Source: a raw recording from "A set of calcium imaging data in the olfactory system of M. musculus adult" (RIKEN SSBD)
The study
In vivo two-photon calcium imaging of the adult mouse olfactory system, from sensory neurons to mitral/tufted (M/T) cells, comparing activity during nasal airflow and during odors at several dilutions.

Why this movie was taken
It is one recording of many in the collection, and was not chosen for what it shows. A living, tracheotomized mouse expresses the calcium indicator GCaMP3 in M/T cells of the olfactory bulb (dendrites in glomeruli, inferred). Odor: propionaldehyde, 1:1000 (inferred from the file name). Artificial sniffing, one cycle per 0.6 s (inferred). Stimulus times are not recorded; odor onset is inferred at about 55 s, and its end is unknown. Both panels show the same 509 x 509 µm field. Left: fluorescence in gray. Right: dF/F against the mean of 48-53 s: black no change, red +30%, yellow +80%, white +150% or more, blue -25%, cyan -50%. There are 88 frames, 0.429 s apart (3-frame running mean), covering 39.9-77.3 s of an 81 s recording. There is no motion or bleaching correction; single sniffs cannot be resolved, and flicker or banding may be aliasing.

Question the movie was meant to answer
Does M/T cell calcium signal change around the time of odor delivery, and if so where, in which direction and for how long?

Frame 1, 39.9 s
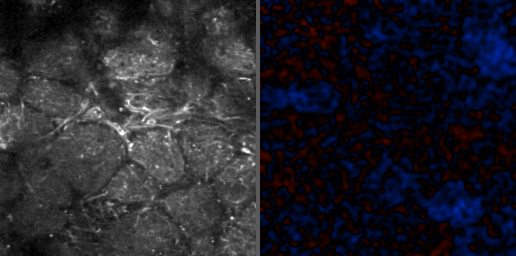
Mitral and tufted cells, the output neurons of the olfactory bulb, fill this field with their GCaMP3-labelled apical dendrites. The tufts pack into rounded glomeruli separated by dark seams, where unlabelled periglomerular cells and glia probably lie, and brighter dendrite-like processes run between them. From other work, each glomerulus collects axons of sensory neurons expressing one odorant receptor. Those axons release glutamate onto the tufts, depolarization lets calcium in, and GCaMP3 brightens; local interneurons can inhibit the same tufts. Propionaldehyde should therefore excite some glomeruli and perhaps suppress others. Airflow alone can also drive the pathway, because some sensory neurons are mechanosensitive: about half of glomeruli receive airflow-driven input under artificial sniffing or steady airflow (reviewed in PMC13116878).

Odor is not expected for about another 15 s, and most glomeruli sit near their 48-53 s reference, with only fine-grained noise in dF/F. Three are modestly dimmer: a bright glomerulus at the far upper edge (about -9%), a polygonal glomerulus below the central cluster (about -7%) and an elongated one on the opposite side of the field (about -5%). Because these deficits roughly follow whole glomeruli, they probably reflect lower tuft calcium now than during the reference period, through ongoing or airflow-driven activity that varies by glomerulus. Slow tissue drift could contribute. The pre-odor bulb is thus not uniformly at rest, so a later rise must exceed these fluctuations to count as an odor response.

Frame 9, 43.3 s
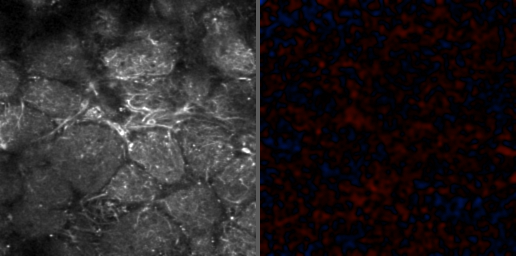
The mitral/tufted network is still fluctuating before the odor, and individual glomeruli dim and recover at different times. The polygonal glomerulus and the elongated one, both dim at the start, mostly return toward reference. Around 41-42 s the smaller glomerulus beside the polygonal one dims, with weaker dimming in some neighbours, then it recovers. The glomerulus at the far upper edge returns to reference, dips again near 42.9 s and is back by 43.3 s, when much of the field sits faintly above reference.

Such separate, reversible changes make slow drift a weaker explanation than I suggested earlier. They fit fluctuating input to tufts that share a glomerulus: around 41 s, a dendrite-like process joining the small glomerulus dims along with it. Sensory airflow drive, local inhibition or both could be responsible, but sniff-linked signals sampled this slowly may alias into similar waxing and waning. No glomerulus shows a sustained rise, so this remains baseline variability.

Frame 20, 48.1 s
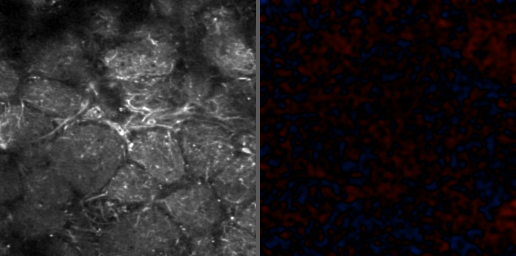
Mitral/tufted tufts are now showing brief calcium rises, glomerulus by glomerulus, still before the expected odor. Near 45.1 s the polygonal glomerulus and its smaller neighbour brighten together, modestly, then fade within about a second. The oval glomerulus above them, slightly below reference at 44.2 s, is clearly raised by 46.3 s, declines at 47.2 s and is near reference by 48.1 s. Meanwhile its lateral neighbour dips, most clearly at 47.2 s, and recovers.

These rises fill glomeruli and stop near their borders, which supports shared input to sister tufts. Bursts of sensory or airflow-driven excitation, amplified by coupling among tufts, could produce them. The opposite changes next door could reflect interglomerular inhibition or simply unsynchronized activity. The bright upper glomerulus near the edge also goes from dim at 47.2 s to faintly raised at 48.1 s. The general quiet at 48.1 s is partly expected, since this moment falls in the reference window.

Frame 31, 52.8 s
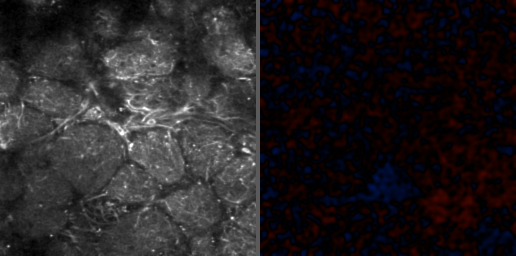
The mitral/tufted tufts keep fluctuating glomerulus by glomerulus, with no sustained rise before the expected odor. The polygonal glomerulus is below reference at 48.9-49.8 s, while the oval one is slightly raised at 49.8 s. The small glomerulus brightens at 51.1 s but has fallen below reference by 51.9 s and stays low at 52.8 s, as its polygonal neighbour rises.

These two glomeruli brightened together near 45 s, so their opposite signs now argue against a fixed shared drive. Independently timed sensory input would explain this; interglomerular inhibition is possible but not shown. As at 41 s, the attached dendrite-like process dims with the small glomerulus, strengthening the idea that it belongs to those tufts.

This interval is nearly all inside the reference window, so dips and rises must roughly cancel: the dimming may be the end of a calcium transient rather than active suppression. These changes remain small, setting the variability an odor response must exceed.

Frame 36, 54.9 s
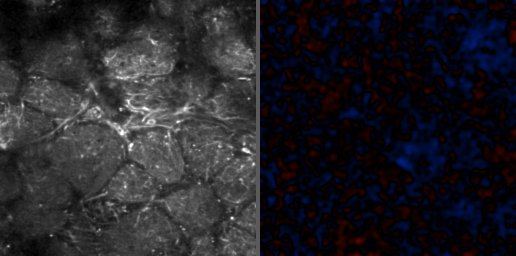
The mitral/tufted tufts remain in their fluctuating pre-odor state, and no glomerulus yet shows a rise that could mark odor arrival. The small glomerulus stays below reference through 53.7 s, about two seconds in all, then recovers by 54.5 s. Its attached process is dim with it at 53.2 s, again consistent with shared calcium dynamics. The polygonal glomerulus loses its rise by 53.2 s and then dips slightly, while the oval glomerulus's lateral neighbour is faintly raised around 53.7-54.1 s.

By 54.9 s the oval glomerulus and the bright one near the upper edge are both dim; the latter had already dipped at 53.7 s and partly recovered. Less sensory drive or more local inhibition could lower tuft calcium this way. Although this borders the inferred odor onset, the dips resemble earlier ones in size, so calling them odor-evoked suppression would be premature. They would need to persist or deepen.

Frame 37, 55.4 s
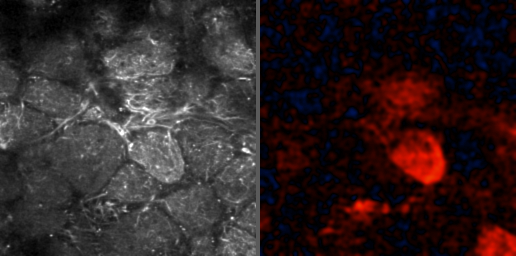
A selected set of mitral/tufted tufts is now strongly excited, the first change to clearly exceed the baseline fluctuations and one that matches the inferred odor onset. Within one frame the oval glomerulus goes from about -4% to +20-25%, reaching +30% in places and filled almost to its border, so its dip at 54.9 s was not lasting suppression. A corner glomerulus rises as much, and the diffuse tuft region above the oval one and a patch among the tangled processes beside the small glomerulus rise by about 15-20%.

Propionaldehyde probably activates the receptors feeding these glomeruli, whose sensory axons release glutamate and drive calcium into the tufts; a sniff-driven burst remains possible until the rise persists. The oval glomerulus's lateral neighbour stays near or faintly below reference and the polygonal one barely changes, arguing against a field-wide brightness shift. That patchiness fits receptor-specific input, perhaps sharpened by local inhibition. Frame averaging blurs the exact onset.

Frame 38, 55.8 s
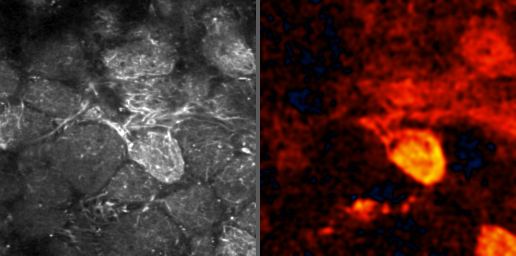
The odor-matched excitation is growing and recruiting more mitral/tufted tufts. The oval glomerulus climbs from just over +20% to about +55%, the corner glomerulus reaches about +45%, and the tangled-process patch near the small glomerulus strengthens. This no longer resembles the brief, modest pre-odor rises. Part of the ramp is frame averaging, so the true onset is probably steeper.

The bright upper-edge glomerulus, across the process bundle and slightly below reference a frame ago, now rises to just under +30% throughout, and fainter rises spread through the tufts around it. Its one-frame lag is too short to read as weaker or slower receptor activation, since averaging and scanning blur timing by about a frame, and in one of two repeat recordings it rises together with the oval. Dendrite-like processes reaching the oval glomerulus's tip brighten with it, as does the bundle beyond, so calcium probably rises in dendritic shafts as well as tufts, though out-of-focus light may add a diffuse component.

The oval glomerulus's lateral neighbour and the polygonal glomerulus stay within a few percent of reference, so the excitation remains selective. Local inhibition could be holding them down, but neither dips beyond its baseline range.

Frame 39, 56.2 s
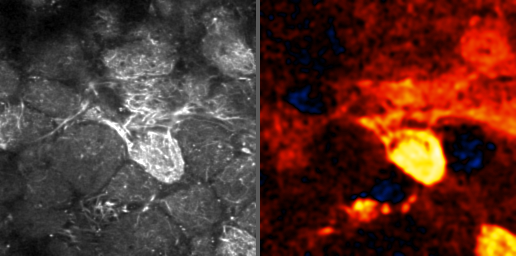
The odor-matched excitation is still building, most steeply in the mitral/tufted tufts that responded first. The oval glomerulus now reaches roughly +100%, and the corner one slightly more than +70%. Rising for more than one 0.6 s sniff cycle, even allowing for averaging, makes a single sniff-driven burst less likely. Continued sensory input probably adds calcium faster than the tufts clear it, and GCaMP3's slow kinetics smooth the climb. The upper-edge glomerulus gains little, reaching only about +35%, so its drive is either weaker or already levelling off.

The diffuse tufts and the bundle strengthen. Near the oval's tip, separate bright strands with darker gaps between them support calcium entry in dendritic shafts, rather than only out-of-focus light.

Part of the glomerulus wedged between the oval one and the tangled-process patch dims slightly, as does part of the elongated one, and the oval's lateral neighbour sits just below reference. Interglomerular inhibition or reduced spontaneous input could explain this, but these dips are only a few percent, within baseline size, and must last to count. The polygonal glomerulus edges up by about 7%, which could be scattered light from the oval or the start of its own response.

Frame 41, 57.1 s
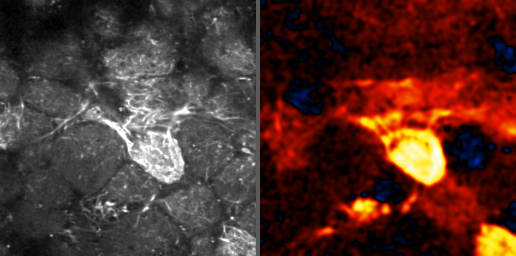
The strongly driven mitral/tufted tufts now hold near a high level while a weaker partner drops out. The oval glomerulus levels off near +115%, the corner one near +80%, and the tangled-process patch gains a little more. Sustained sensory input probably balances calcium clearance there, although GCaMP3 could also be compressing further rises.

The upper-edge glomerulus instead falls from about +30% to near reference within one frame, with its brightest part slightly below. Its abrupt rise, flat level and abrupt fall span three frames, just as averaging would spread one bright frame, so its tufts probably produced a short burst at odor arrival, lasting about half a second. The tissue stays in place to within about half a micrometre, and the same glomerulus brightens at onset in two repeat recordings, so a chance tissue shift is unlikely. Its input may have adapted quickly, or inhibition recruited at onset may have cut the burst short. The diffuse tufts and the tissue around it weaken too.

The polygonal glomerulus, between the oval and corner ones, begins a modest rise to about +17%, perhaps slower recruitment. The oval's lateral neighbour stays faintly low, by only a few percent, so inhibition there is possible but not shown.

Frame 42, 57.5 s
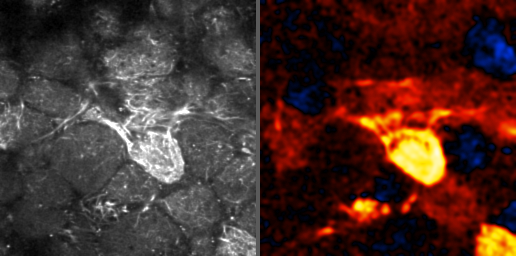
The upper-edge glomerulus now swings from its brief onset burst to below reference, while the strongly driven mitral/tufted tufts hold their response with a slight easing. Two frames after about +30%, its tufts average about -10%, and nearly -20% in their brightest part. Tufts can fall this way only if they carried some calcium during the reference period, so ongoing or airflow-driven activity has probably dropped. The dip directly follows the glomerulus's own burst, which fits a quick loss of sensory input or inhibition recruited at odor onset; in other work some glomeruli show such excitation and suppression already in the glutamate released onto M/T dendrites (PMC8059884). Its average depth still resembles the dip this glomerulus showed at 39.9 s, so persistence is the test.

The oval glomerulus slips to about +100%, the corner one to about +70%, and the tangled-process patch barely changes, as expected if sensory input and calcium clearance nearly balance. The diffuse tufts weaken further, so their drive is probably waning or adapting. The oval's lateral neighbour and part of the elongated glomerulus are low by only a few percent, whereas the dip in the wedged glomerulus is fading.

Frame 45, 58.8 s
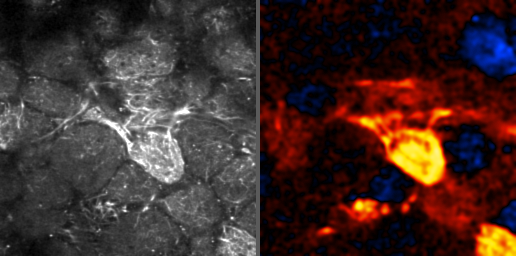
The mitral/tufted response is now easing where excitation was strongest, while suppression of the upper-edge glomerulus strengthens and persists. The oval glomerulus slips from about +100% to +80%, one set of its attached shafts fades slightly, and the diffuse tufts and bundle beyond weaken too. GCaMP3 would normally fall much further in this time if input had stopped, so sensory drive probably continues but adapts, or is trimmed by inhibition onto sensory axons and tufts. In other work, the weakening of glomerular responses after long odor exposure traced to the sensory neurons rather than to bulb synapses (PMC4585128). The corner glomerulus nearly holds at about +70%, so this decline varies by glomerulus.

The upper-edge glomerulus stays low across nearly all its area, now about -14% on average and approaching -25% in places. That is deeper and broader than the pre-odor dips, and it follows the burst at odor arrival, favouring odor-evoked suppression, by interneuron inhibition or reduced airflow-driven input. The oval's lateral neighbour remains slightly low too. The wedged glomerulus dims again, by about 3%.

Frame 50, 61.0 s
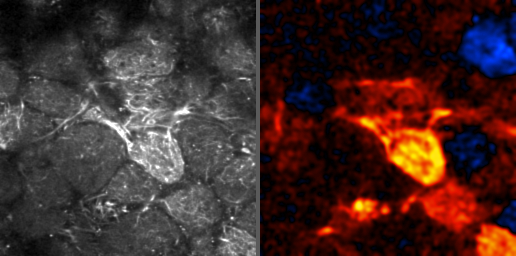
The mitral/tufted response is shifting between glomeruli: the early, strong responders decline while a late one is still being recruited. The oval glomerulus eases from about +80% to +65%, and the corner glomerulus, which had nearly held until now, slips from about +70% to +50%. Over the same two seconds, the polygonal glomerulus between them climbs from about +15% to nearly +30%, filling nearly to its border. That supports slower recruitment and argues against bleaching or a field-wide drift behind the declines. Weaker input that builds over several sniffs, or release from local inhibition, could explain the late climb, while adaptation or presynaptic inhibition probably trims the early responders. In other work, glutamate release onto M/T dendrites likewise adapts in some glomeruli and builds up in others during one odor (PMC8059884).

The upper-edge glomerulus stays near -15% on average, and -20 to -25% in its deepest part, now for over three seconds, and the oval's lateral neighbour also remains slightly low, strengthening the case for sustained suppression. The wedged glomerulus instead returns close to reference by 59.7 s and then sits just above it, so its dip was transient and less clearly odor-linked.

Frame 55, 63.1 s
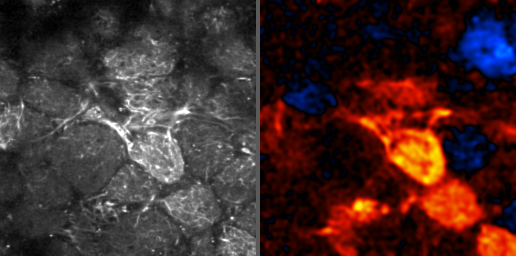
The mitral/tufted population keeps redistributing its activity, with late recruitment continuing as the early responders decline more slowly. The oval glomerulus eases only from about +65% to +57%, and the corner one slips to about +40%, so adaptation or presynaptic inhibition is probably acting on continuing sensory input rather than after its end. The polygonal glomerulus climbs to roughly +40%, now nearly evenly across its tufts. Sister tufts therefore still seem to share a growing drive, and continuing odor input looks more likely than the tail of a finished response.

A second late rise becomes clear from 61.8 s in the fine processes bordering the tangled patch, and spreads away from the oval glomerulus to about +20% by 63.1 s. The wedged glomerulus and its attached process creep up too, to about +8% and +13%. These processes may belong to weakly driven tufts; the tissue does not shift, and the same processes rise late in two repeat recordings, so a focal change is unlikely.

The upper-edge glomerulus stays low for over five seconds, near -20% on average and beyond -25% in part, while the elongated one now dims by about 5% across most of its area. Suppression is thus deepening alongside late excitation, consistent with sustained interneuron inhibition or reduced airflow-driven input.

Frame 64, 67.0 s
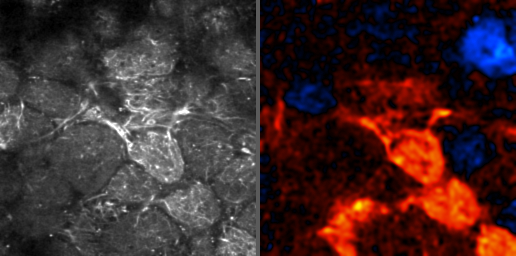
The mitral/tufted response is converging: the early oval glomerulus keeps losing calcium while the late polygonal one has reached its peak and begun to ease. The oval slides gradually from about +57% to just under +40%, with no sudden break, so adaptation or presynaptic inhibition looks more likely than abrupt odor removal, although a slowly clearing odor could look similar. The polygonal glomerulus peaks near +47% around 64.0-64.4 s and settles to about +40%, so its slow recruitment has probably run its course.

The fine processes beside the tangled patch strengthen to about +33% and level off from about 66 s, and the corner glomerulus holds between +35% and +50%, so decline is still glomerulus-specific rather than bleaching. One short shaft at the oval's edge has hardly declined from its early level, still near +60%, while the adjoining tufts fade; it may clear calcium differently or belong to other cells.

The upper-edge, elongated and oval-neighbour glomeruli remain suppressed, the first by more than 20% and now for over nine seconds, which fits maintained inhibition or persistently reduced airflow-driven input.

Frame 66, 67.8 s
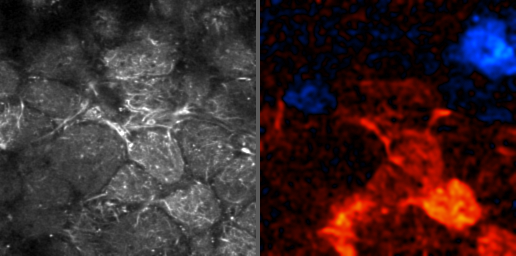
The early mitral/tufted responders now lose calcium abruptly, the first clear break in their slow decline. The oval glomerulus slips only modestly by 67.4 s, then falls to just under +20% by 67.8 s, roughly half its level a second earlier. The corner glomerulus drops to about +25%, and the diffuse tufts and the early tangled-process patch fade with it. Sensory drive has probably stopped or fallen sharply, so odor removal, about 12 s after onset, is now more plausible than continuing adaptation; two repeat recordings break at almost the same time, as a timed odor end would require. The polygonal glomerulus nevertheless holds near +40-45%, perhaps through lingering odor or persistent dendritic activity. The oval's attached shafts stay brighter than its tufts, largely because they had declined less beforehand.

As the oval falls, its lateral neighbour returns to or just above reference, and the wedged glomerulus, already slightly raised for several seconds, climbs to about +13%. The neighbour's timing fits release from interglomerular inhibition, though returning airflow-driven input would look similar. The wedged glomerulus began rising earlier, so release at odor end cannot explain all of its climb. The upper-edge glomerulus dims further, past -25% on average, and the elongated one stays low, so recovery is not uniform.

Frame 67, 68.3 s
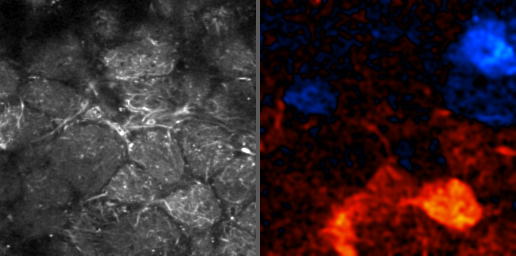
The early mitral/tufted responders have now almost finished their odor-matched response. The oval glomerulus falls from just under +20% to near reference, with a few spots slightly below, the corner glomerulus drops to about +10%, and the diffuse tufts lose nearly all their rise. A collapse this fast, close to what GCaMP3 can report after averaging, fits calcium entry largely stopping, probably because sensory input ended, perhaps helped by inhibition. The oval's attached shafts now fade strongly too, so any slower clearance there amounts to only a brief lag. The early tangled patch falls with them, to less than half its level at 67.0 s.

The polygonal glomerulus still holds near +45%, and the fine processes adjoining the tangled patch, recruited later, stay near +34%, so shutdown depends on the glomerulus. Lingering odor at a different receptor or persistent dendritic activity could explain this.

The oval's lateral neighbour and the wedged glomerulus now stand about 10-15% above reference, strengthening the case for release from inhibition or returning airflow drive in the neighbour. The upper-edge glomerulus is at its lowest, near -28%, the elongated one stays low, and the region between the upper-edge glomerulus and the oval's neighbour dims further, so suppression is not ending everywhere.

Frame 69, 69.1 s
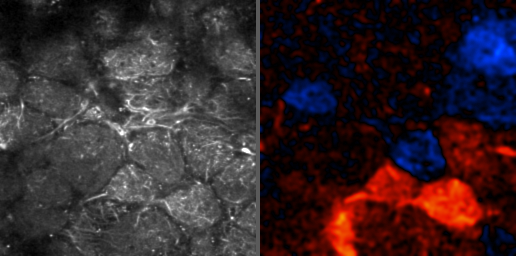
The early mitral/tufted responders now undershoot, passing from excitation to below their pre-odor calcium level. The oval glomerulus drops below reference across most of its tufts by 68.7 s and averages about -7% at 69.1 s; its attached shafts turn slightly negative too, and the corner glomerulus begins to dip. Lost odor drive alone would only return the tufts to baseline, so ongoing activity has probably been silenced as well. Quieter sensory neurons after strong stimulation, lingering presynaptic inhibition or a dendritic afterhyperpolarization could do this, but the dip is still close to baseline size and must persist.

The oval's lateral neighbour reaches about +14% and the wedged glomerulus about +20%, along with its attached process, which runs toward the late-recruited processes and reaches +35%. The neighbour rises just after odor end in two repeat recordings as well, so this is probably odor-linked release from inhibition, or rebound. The polygonal glomerulus eases to about +35%, perhaps starting its own decline. The upper-edge glomerulus recovers from -28% to -17% as the odor response ends elsewhere, suggesting that part of its suppression depended on the odor, while the elongated one stays near -9%.

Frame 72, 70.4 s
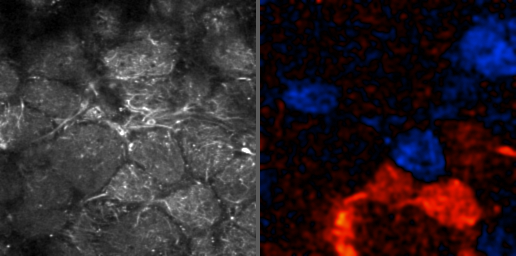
The early mitral/tufted responders remain in their undershoot while the activity that rose around odor end begins to relax. The oval glomerulus reaches about -10%, more evenly across its tufts, and the corner glomerulus dips over a broader area. After nearly two seconds, a post-excitatory drop in ongoing activity looks more likely than a momentary fluctuation, whether from quieter sensory axons, lingering inhibition or reduced tuft excitability.

The oval's lateral neighbour fades to about +7% and the wedged glomerulus eases to about +16%, although the oval is still low. This fits a brief rebound at odor end better than a simple reciprocal link to the oval's activity. The polygonal glomerulus slips from about +35% to +25%, its attached process still raised with it, and the late processes beside the tangled patch hold near +30%, while the early tangled patch itself is down to about +10%. Calcium entry in the late group probably continues, since GCaMP3 alone would decay faster.

The area between the upper-edge glomerulus and the oval's neighbour returns mostly to reference, but the upper-edge glomerulus stays near -15% and the elongated one near -10%, so recovery has different local timing.

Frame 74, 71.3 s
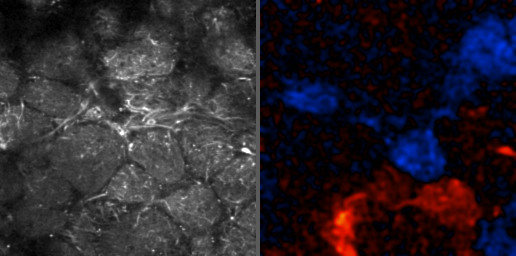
The late-recruited mitral/tufted tufts are now losing calcium faster, about three seconds after the early responders collapsed. The polygonal glomerulus falls from about +25% to +13%, across nearly all its tufts and with its attached process fading less. Its remaining drive is probably running down, whether from residual odor clearing its receptors or from persistent dendritic activity ending. The fine processes that joined late, beside the now nearly quiet tangled patch, still hold near +25%, so shutdown still differs between groups of dendrites.

The wedged glomerulus drops to below +10% and the oval's lateral neighbour returns nearly to reference, completing a rise of about three seconds. The oval glomerulus stays near -10% throughout, which strengthens the brief-rebound reading: its low activity alone does not keep these neighbours raised. The oval's shafts now sit about as far below reference as its tufts, so shafts and tufts probably belong to the same cells.

The upper-edge and elongated glomeruli remain suppressed, the former perhaps slightly less deeply. The strip next to the upper-edge glomerulus, toward the oval's neighbour, is again faintly dim, by only a few percent, which renewed inhibition or fluctuating airflow-driven input could explain.

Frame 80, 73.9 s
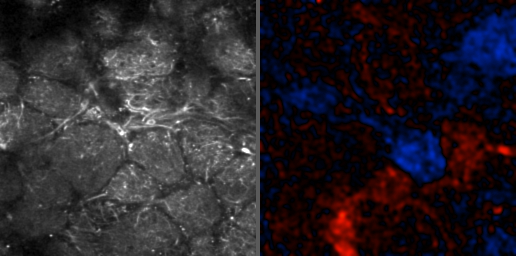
The mitral/tufted response is nearly over in the polygonal glomerulus, while sustained suppression lifts unevenly. Its tufts fall from about +13% to +5% by 72.1 s, linger unevenly, then reach reference by 73.9 s, with the attached process fading to only faintly raised. Its residual drive has probably run out, about six seconds after the early responders collapsed. The late-recruited fine processes are also weakening but stay clearly raised, near +17%, perhaps through slower odor clearance or persistent dendritic activity.

The oval's lateral neighbour climbs again from about 72 s to roughly +10%, filling to the shared border, while the oval stays near -10%. In two repeat recordings the first rise also follows odor end, whereas no second rise comes consistently at this time. The first therefore still looks like an odor-linked rebound, and this one like returning airflow-driven or spontaneous input fluctuating separately in this glomerulus.

The elongated glomerulus recovers from about -10% to -6%, while the upper-edge one recovers only slightly, to about -10%. Inhibition or sensory drive therefore probably recovers on a local timetable. The oval's undershoot, now about five seconds long and deeper than its pre-odor dips, supports a real post-odor effect.

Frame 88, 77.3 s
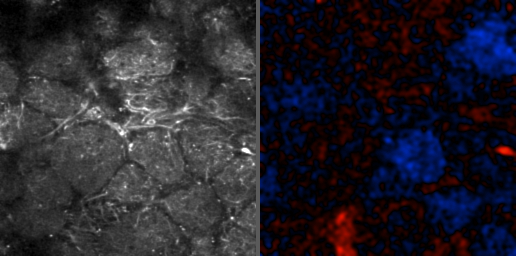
The polygonal mitral/tufted glomerulus now passes from excitation into undershoot, as the early responders did. Near reference at 73.9 s, its tufts turn faintly negative from 74.3 s and reach about -7% by 77 s. That is no deeper than its dip at 39.9 s, but a similar small undershoot ends its response in two repeat recordings. The oval glomerulus stays low, near -9%, and the corner one also remains dim. Because each undershoot follows that glomerulus's own response, reduced sensory-axon output or tuft excitability after strong drive looks more likely than a shared signal at odor end, although feedback inhibition is possible.

The oval's lateral neighbour loses its second rise by about 76-77 s and the wedged glomerulus slips to or just below reference, fitting the fluctuating input I favoured at 73.9 s. The elongated glomerulus wavers between -5% and -8%, so its recovery is incomplete.

The upper-edge glomerulus remains near -12%, about 20 s after its brief onset burst gave way to suppression, suggesting prolonged inhibition or lost airflow drive. Slow drift is less likely, because the large unresponsive glomerulus ends within about 1% of reference and repeats show the same burst and dip. The late-recruited fine processes stay raised, near +12%, as does a short bright process beside the oval's neighbour, so not all dendrites have returned to their pre-odor state.

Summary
Mitral/tufted (M/T) tufts in each glomerulus pool input from sensory axons expressing one receptor (known from other work), while interneurons can inhibit them. Before about 55 s, tufts fluctuated glomerulus by glomerulus, by less than 10%. At 55.4 s the oval, corner and diffuse tufts and a tangled-process patch rose together. The oval peaked near +115% at 56.7 s, then declined slowly to just under +40%, probably through adaptation or presynaptic inhibition. The upper-edge glomerulus burst to about +35% for roughly one frame, then fell below reference and stayed there. The polygonal glomerulus climbed from about 57 s to +47% by 64 s, and fine processes beside the tangled patch rose from about 60-62 s. At 67.8-68.3 s the early responders, tangled patch included, collapsed, probably because odor ended, while the polygonal glomerulus stayed raised until about 73 s. The oval and polygonal glomeruli then fell about 10% and 7% below reference.

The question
The movie answers largely, apart from cause. M/T calcium clearly changes, in both directions, at the inferred onset. Excitation is selective and lasts about 12-13 s in the oval and corner glomeruli (55.4-68.3 s) but about 16 s in the polygonal one (57-73 s). The upper-edge glomerulus is biphasic: a burst at 55.8-56.7 s, then suppression from 57.5 s to the end, deepest near -28% at 68.3 s. The elongated glomerulus dims slowly, by up to 10%. The oval's neighbour dims only a few percent until about 67 s, then rebounds to +14%. Two repeat recordings of the same field show the same main excitation, the same collapse time to within half a second, the upper-edge burst and dip, and the neighbour's rebound, so these follow the stimulus. Depth of suppression varies: the upper-edge dip is shallower in one repeat, and the elongated dip nearly absent in the other. Without recorded stimulus times or an airflow-only control, odor itself cannot be fully separated from a timed airflow change.

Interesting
1. The polygonal glomerulus starts one to two seconds late, peaks about nine seconds after onset and outlasts the early responders' collapse by about five. Lower-affinity receptors, slow odor clearance or persistent dendritic activity could explain this. The timing is clear and repeats, the cause is not. In other work, glutamate input to M/T dendrites can itself build up slowly (PMC8059884), so image sensory-axon calcium alongside M/T tufts, with measured odor concentration.

2. The upper-edge glomerulus fires briefly, then is suppressed for about 20 s. M/T suppression elsewhere nearly always came with reduced glutamate input (PMC8059884), so lost sensory input deserves testing beside interneuron inhibition. I am sure of the sequence, unsure of the cause. Glutamate and calcium imaging in the same tufts would decide.

3. The oval falls below reference after 68.7 s, the polygonal glomerulus only from about 74 s, each after its own response. This suggests local loss of axon output or tuft excitability. I am fairly sure for the oval, less so for the polygonal one, whose dip only matches its pre-odor range. Record longer, vary dilution, and block GABA-B receptors locally.

4. Two neighbouring sets of tangled processes respond at different times: one rises at 55.4 s and collapses with the oval, the other rises from about 60-62 s, reaches +35% near 68.7 s and is still about +12% at 77.3 s. They may belong to cells serving different glomeruli. I am sure they differ in place and timing, less sure of their identity; the tissue did not shift and the repeats agree. Sparse labelling and volumetric imaging would trace them.

